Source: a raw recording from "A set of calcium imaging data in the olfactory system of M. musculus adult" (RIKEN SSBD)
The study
The authors image GCaMP signals by two-photon microscopy at several stages of the olfactory system of living mice, and compare activity during nasal airflow and during odors at several dilutions.

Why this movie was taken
It is one trial of a concentration series that also has blank trials and a benzaldehyde mixture. The mouse is tracheotomized, with artificial sniffing at one cycle per 0.6 s (inferred). The label 'Varmix8100' is read as a mixture containing valeraldehyde at 1:8100; proportions are unknown. GCaMP3 is in mitral/tufted cells of the olfactory bulb, probably dendrites in glomeruli (inferred). Both panels show the same 509 x 24 µm strip, 0.66 µm per pixel before 3x enlargement. Top: fluorescence in gray. Bottom: dF/F against the mean of 48-53 s, 4 µm blur: black no change, red +30%, yellow +80%, white +150% or more, blue -25%, cyan -50%. There are 207 frames, 0.106 s apart, each the mean of 3 scans, from 48.0 to 69.8 s of a 73 s recording. Stimulus times were not recorded; onset near 55 s is inferred from other trials sampled in the series. Motion and bleaching are not corrected, and detector offset is not subtracted.

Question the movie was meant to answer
Does fluorescence along the strip change during this trial and, if so, where, when and in which direction?

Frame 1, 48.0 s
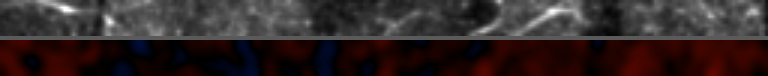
Mitral and tufted cells, the bulb's output neurons, probably fill this strip with their dendrites. Each principal apical dendrite typically branches into a tuft inside one glomerulus, where axons of sensory neurons sharing one odorant receptor release glutamate onto it. Depolarization opens calcium channels, calcium binds GCaMP3 and fluorescence rises; periglomerular and short-axon cells can inhibit the tufts and lower it. Fine-grained patches of neuropil look like tufts of neighbouring glomeruli, and the thin, bright curved processes are probably thicker dendrites. The dark gaps between them may be vessels or unlabelled cell bodies, which this marker cannot tell apart.

Because artificial sniffing drives air through the nose every 0.6 s, the network is not silent even without odor: in other work, airflow alone activates some sensory neurons mechanically. The trial asks whether a dilute valeraldehyde-containing mixture excites or suppresses particular glomeruli beyond that rhythm.

Now, about 7 s before the inferred onset, the dendrites sit near resting calcium. Changes are small and patchy, mostly slightly above baseline, most evenly in the neuropil beyond the brightest process and its neighbouring dark gap. This frame belongs to the baseline window, so that slight excess could be sniff phase, early bleaching, motion or noise; one frame cannot separate them.

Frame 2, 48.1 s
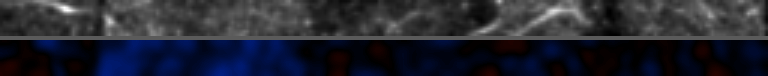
The tufts in one patch of neuropil now carry less calcium than their own baseline average. GCaMP3 fluorescence falls modestly, to about 7% below baseline, across the whole fine-grained patch between the bright process beside the narrow dark gap and the wide darker zone. Because the drop stops near the patch's borders, it looks like a shared state of dendrites in one glomerulus, or perhaps two adjoining ones. The remaining neuropil only loses its slight excess and returns close to baseline.

This is probably the trough between artificial sniffs: airflow-driven glutamate input pauses and calcium is cleared, perhaps helped by periglomerular inhibition. That reading predicts a return about every 0.6 s. GCaMP3 at body temperature dims with a half-time near 0.13 s (PMC4630588), so a fall this small in 0.1 s needs no other cause, though a slight focus shift cannot be excluded from one step. The processes stay in place, and the earlier excess vanished too fast for bleaching to explain it. Odor is not expected yet.

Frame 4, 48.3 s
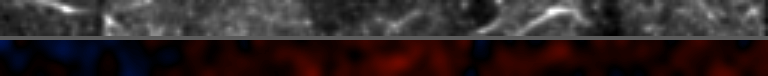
Dendrites across most of the strip leave their shared trough together: GCaMP3 fluorescence first dips by up to about 7% in nearly all the neuropil, least in the wide dim zone, then within about 0.1 s rises to roughly 3-6% above baseline. The rise runs from the far part of the fine-grained patch through the wide dim zone to the neuropil at the far end, while the tufts nearest the narrow dark gap only recover close to baseline.

Because both dip and rise cross several presumed glomeruli, my earlier reading of a state confined to one patch now looks too narrow. A new sniff could do this if airflow drives many receptor types at once, with the lagging tufts receiving weaker or later input. The slight excess at 48.0 s would then be the tail of the previous sniff's high phase. Brain pulsation or a focus shift could still contribute. The rise is slightly ahead in the dim zone; because the detector offset is not subtracted, dF/F there is more likely understated than inflated. Odor is still not expected.

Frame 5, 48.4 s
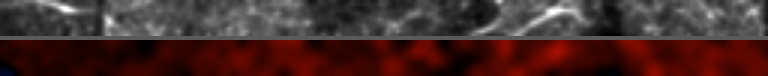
The calcium rise now takes in nearly every dendritic tuft in the strip. The tufts flanking the narrow dark gap, which lagged slightly below baseline, climb to about 5% above it, and the arch tufts and the far-end neuropil beyond the other dark gap gain most, reaching about 11-12% above baseline. The wide dim zone has largely stopped climbing, at about 8%, so its dendrites may be nearing their peak while the two ends catch up.

A stagger of up to about 0.1 s would fit one artificial sniff driving glomeruli with different receptor types at slightly different latencies, blurred by GCaMP3's own rise. Fluorescence also rises by about 5% over the dark gap near the far end, where few labelled dendrites are in focus; light from active neuropil above, below and beside it probably explains that, though a small focus shift shared by the strip could add to it. The processes keep their shape and position, which argues against a large sideways movement. If sniffing paces this, the strip should fall soon and rise again about 0.6 s later.

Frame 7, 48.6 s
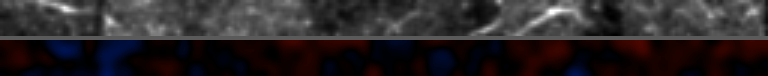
The dendrites lose their shared calcium excess together. GCaMP3 fluorescence stays roughly 5-11% above baseline for one more sample, including in the tufts flanking the narrow dark gap, then drops to within about 3% of baseline along nearly the whole strip within about 0.1 s. Small parts of the tufts around that gap dip slightly below baseline, while the far-end neuropil keeps a faint excess.

The fall predicted for a sniff has come. It follows the previous one, at 48.1 s, by about 0.5 s, roughly the sniff period at this sampling.

An abrupt drop of this size does not require movement. GCaMP3 releases calcium with a half-time near 0.13 s at body temperature (PMC4630588), so a brief pause in airflow-driven glutamate input can lower fluorescence by several percent in one sample. The labelled processes stay in place, but a small shift of the focal plane with heartbeat or breathing could still add to it. No glomerulus yet stands out with a lasting response of its own.

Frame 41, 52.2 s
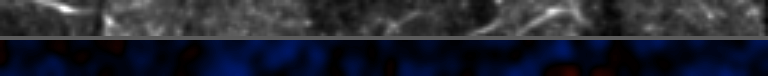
The dendrites keep cycling around the same resting calcium level, with no glomerulus lastingly gaining or losing activity of its own over these 3.6 s. In the latest cycle, GCaMP3 fluorescence falls to about 4-8% below baseline along most of the strip, stays low for about 0.2 s, rises about 3-7% above it, then drops again to the slight deficit seen now. The arch tufts made one deeper dip, about 15% at 51.2 s, and recovered on the next rise. Processes and neuropil keep their arrangement, and the continued swing to both sides of baseline argues against strong bleaching.

The cycle lasts 0.60 s, the period of the artificial sniff, which makes the airflow a likelier pacemaker than heartbeat or the mouse's own breathing, separated from the nose by tracheotomy. The tufts just beyond the narrow dark gap recovered early this time although they lagged at 48.3 s. Averaged over several cycles, however, the wide dim zone leads slightly and the arch tufts and those before the narrow gap trail by about 0.03-0.05 s. Small fixed latencies between receptor types could do this, with single-cycle variation on top. Movement may contribute, but nothing yet requires it.

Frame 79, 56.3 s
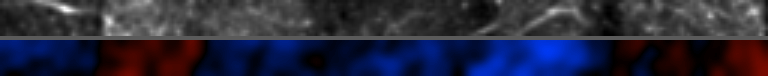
Several groups of tufts have now lost resting calcium and sniff-driven excitation while their neighbours keep both, the first lasting, place-specific change in this trial. A slow decline came first: from about 53.5 s the arch tufts ran roughly 8% below baseline on cycle average, and the farther half of the fine-grained patch and the far-end neuropil slightly less. Between about 55.2 and 56.0 s a step followed. GCaMP3 fluorescence fell to about 20% below baseline around the arch, 15% in the farther half, and 10% in both the wide dim zone and the tufts before the narrow dark gap. The dim zone had just risen to about 10% above baseline, near 55.0 s. At the next shared peak, near 55.6 s, these suppressed tufts barely rose, whereas the half just beyond the narrow gap did, and the far end recovered partly. Both now sit slightly above baseline.

The fine-grained patch therefore probably holds two glomeruli. The step is compatible with odor onset near 55 s, but the earlier decline is not odor-driven if that time is right. Because the sniff rhythm weakens too, odor may be reducing airflow-driven receptor input; in other work, suppressed mitral/tufted calcium was nearly always accompanied by less glutamate (PMC8059884). Periglomerular or short-axon cell inhibition is an alternative. Uneven change with the processes in place makes focus drift an unlikely sole cause.

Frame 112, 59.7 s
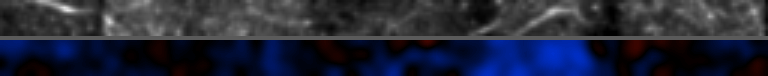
The tufts around the arched process remain suppressed more than three seconds on, while the farther half of the fine-grained patch has largely recovered. Around the arch, GCaMP3 fluorescence ran near 20% below baseline until about 57.5 s and now averages about 14% below, swinging between roughly 9 and 19% as its sniff rhythm, nearly lost at first, partly returns. The wide dim zone kept a milder but purer loss: it sat about 7% below baseline and almost without rhythm while its neighbours cycled, and has now climbed back near baseline with the rhythm still mostly missing.

The farther half of the fine-grained patch now swings around a level a few percent low and briefly rises above baseline. The nearer half has lost its modest excess, which makes true excitation there less likely.

Losing the rhythm in some glomeruli but not others points to less sniff-locked excitation reaching those tufts, either because the receptor neurons respond less to airflow or because inhibition blocks their effect; calcium cannot separate them. A shared brain movement would not stop in one glomerulus and continue beside it. Uneven recovery also argues against uniform bleaching. No tuft shows clear, sustained excitation.

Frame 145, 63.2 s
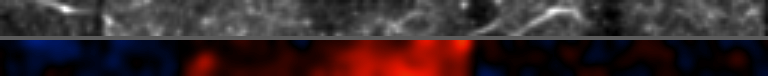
Two neighbouring groups of tufts have now fired, the first clear excitation in this trial. The wide dim zone began creeping above baseline near 60.5 s and rose steeply from about 61.9 s to a GCaMP3 peak near 62.3 s, averaging about 40% above baseline with its brightest parts near 70%. It stayed above 30% until about 62.9 s and has now fallen to 15-20%. Fine processes stand out where the zone had looked nearly empty: its dendrites were labelled, with dim resting fluorescence. The farther half of the fine-grained patch rose with it, from about 61.1 s to roughly 24% at 62.3 s, but has already returned near baseline except for one bright spot, perhaps a single dendrite or small cell. The response stops sharply at the dark gap before the arched process, as expected at a glomerular border.

The arch tufts stayed 5-15% below baseline until about 61.4 s, then within a cycle or two returned to swinging around or above it. Both zones therefore began to rise before the arch was released, so escape from inhibition by the arch alone is unlikely to start the burst. Both had themselves been suppressed, which fits rebound, perhaps at odor offset. Delayed receptor input remains possible because the offset time is unknown. Focus shift alone is unlikely, since neighbouring processes stay in place.

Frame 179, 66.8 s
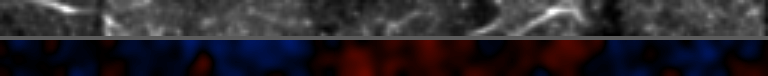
The wide dim zone's tufts have ended their burst, making the excitation a transient of a few seconds. GCaMP3 fluorescence there still peaked near 27% above baseline at 63.5 s, but its troughs were back at baseline by about 64.3 s, and it now cycles from about baseline to 10% above it, much like its neighbours. Its sniff rhythm has returned and its fine processes have dimmed again. As excitatory drive wanes, calcium is pumped out and GCaMP3 releases it, so strong activity probably ended around 64 s; a small excess lingered. This reversal, with the processes in place, further weakens a lasting focus shift. Rebound after odor offset still fits, but delayed receptor input is not excluded.

The tufts that had been held down now overshoot. The arch tufts peak at 16-19% above baseline in several cycles, and the far-end neuropil did the same around 63.5-64.1 s before easing, both above their pre-odor peaks of about 12%. Sniff-driven input may be briefly stronger once suppression lifts, or inhibition briefly weaker. The farther half of the fine-grained patch is only a few percent below the half beside it and still crosses baseline at each shared peak, so it shows no clear renewed inhibition.

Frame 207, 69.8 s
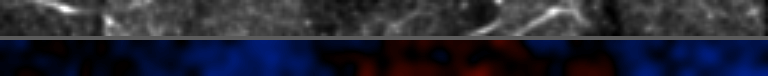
The dendrites have settled back to little more than their shared rhythm, and no tuft is now strongly excited or suppressed. In the latest cycle, GCaMP3 fluorescence rises from a trough to roughly 4-14% above baseline within about 0.2 s, holds briefly, then falls below it across most of the strip. The wide dim zone's tufts no longer exceed their neighbours and swing as before the odor window, so their burst has ended without a lasting calcium rise. The arch tufts reach the highest peaks, and their suppression has not returned.

The farther half of the fine-grained patch remains slightly lower than its neighbours but crosses baseline at the peak, so drift or mild bleaching is plausible. A small rise persists where a bright process borders the dark gap, probably reflecting slight displacement.

Overall, this trial shows local suppression with loss of the sniff rhythm, then delayed, transient excitation in the wide dim zone and the farther half of the fine-grained patch, consistent with odor-linked loss of drive and rebound. A blank trial of the same strip keeps its rhythm without such a step or burst, and a 1:2700 trial repeats both, so an odor link is likely although stimulus times were not recorded.

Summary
Mitral and tufted cell dendrites form glomerular tufts, where receptor-neuron glutamate raises calcium and local interneurons restrain it; GCaMP3 reports the balance. From 48.0 to about 53 s, tufts across the strip rose and fell together, mostly within 5-12% of resting calcium, every 0.60 s, the sniff period. Airflow-driven input probably causes most of this. The rhythm nearly vanishes in some glomeruli while continuing beside them, and sideways shifts stay below about 0.15 µm, so shared movement cannot be the main source. Blank airflow gives the same rhythm.

From about 53.5 s the arch tufts drifted down. Between about 55.2 and 56.0 s several regions dropped: the arch to about 20% below baseline, the farther half of the fine-grained patch to 15%, and the wide dim zone and the tufts before the narrow dark gap to 10%. Their rhythm shrank, to about a third in the dim zone and half in the arch. The nearer half of the patch and the far end kept most of theirs. The farther half had largely recovered by 59.7 s and the arch by about 61.5 s. The dim zone rose from about 60.5 s to a peak near 62.3 s, averaging 40% above baseline with spots near 70%; the farther half reached about 24% with it. The burst had mostly ended by about 64.3 s. The arch and far end then overshot, with peaks of 16-19%. By 69.8 s only the rhythm and small offsets remained.

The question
Yes, fluorescence changes in both directions, at different places and times. It falls around the arch from about 55.3 to 61.5 s (kymograph, 56.3 and 59.7 s frames), and more weakly or briefly in the farther half, the dim zone and the tufts before the narrow gap. It then rises in the dim zone and the farther half at about 61-64 s. The far end shows the rhythm, a slight dip and a late overshoot. Sizes are minimum values because the detector offset is not subtracted. In one blank trial of the same strip no such step or burst occurs, although the arch drifts slowly to about 20% below baseline, so slow arch changes alone are not evidence of odor. A 1:2700 trial repeats both step and burst with similar timing, so odor probably caused them. Stimulus times remain unrecorded, so exact latencies are unknown.

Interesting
1. Suppressed tufts lose both resting calcium and sniff rhythm, most completely in the dim zone, while neighbours keep cycling. This suggests lost airflow-driven excitation. In other work, suppressed mitral/tufted calcium was nearly always accompanied by less glutamate (PMC8059884), which favours reduced receptor input over inhibition acting only on the tufts, but this movie cannot decide. At 1:100 the nearer half and the far end, spared here, are strongly excited, so these may be glomeruli the odor weakly drives. Imaging receptor axons or glutamate would separate the mechanisms.

2. The dim zone and the farther half fire after being suppressed. They begin rising about 0.5-1 s before the arch recovers, so release from the arch alone is unlikely. At 1:100, odor-driven tufts before the narrow gap begin to fall near 61.3 s, which suggests that odor ends about then. The steep rise here follows, as a rebound would, but the early creep needs waning suppression or slow receptor input. Varying odor duration tests it: a rebound should follow offset, whereas a delayed response should stay tied to onset.

3. The arch rhythm shrinks during suppression, then slightly exceeds its earlier size, with peaks of 16-19% from about 62.8 s. The 1:2700 trial shows a similar overshoot. Sniff-driven input may be briefly enhanced after suppression, or inhibition reduced. I am fairly confident of the change and unsure of its cause. Changing sniff rate and pausing airflow during and after odor would test it.

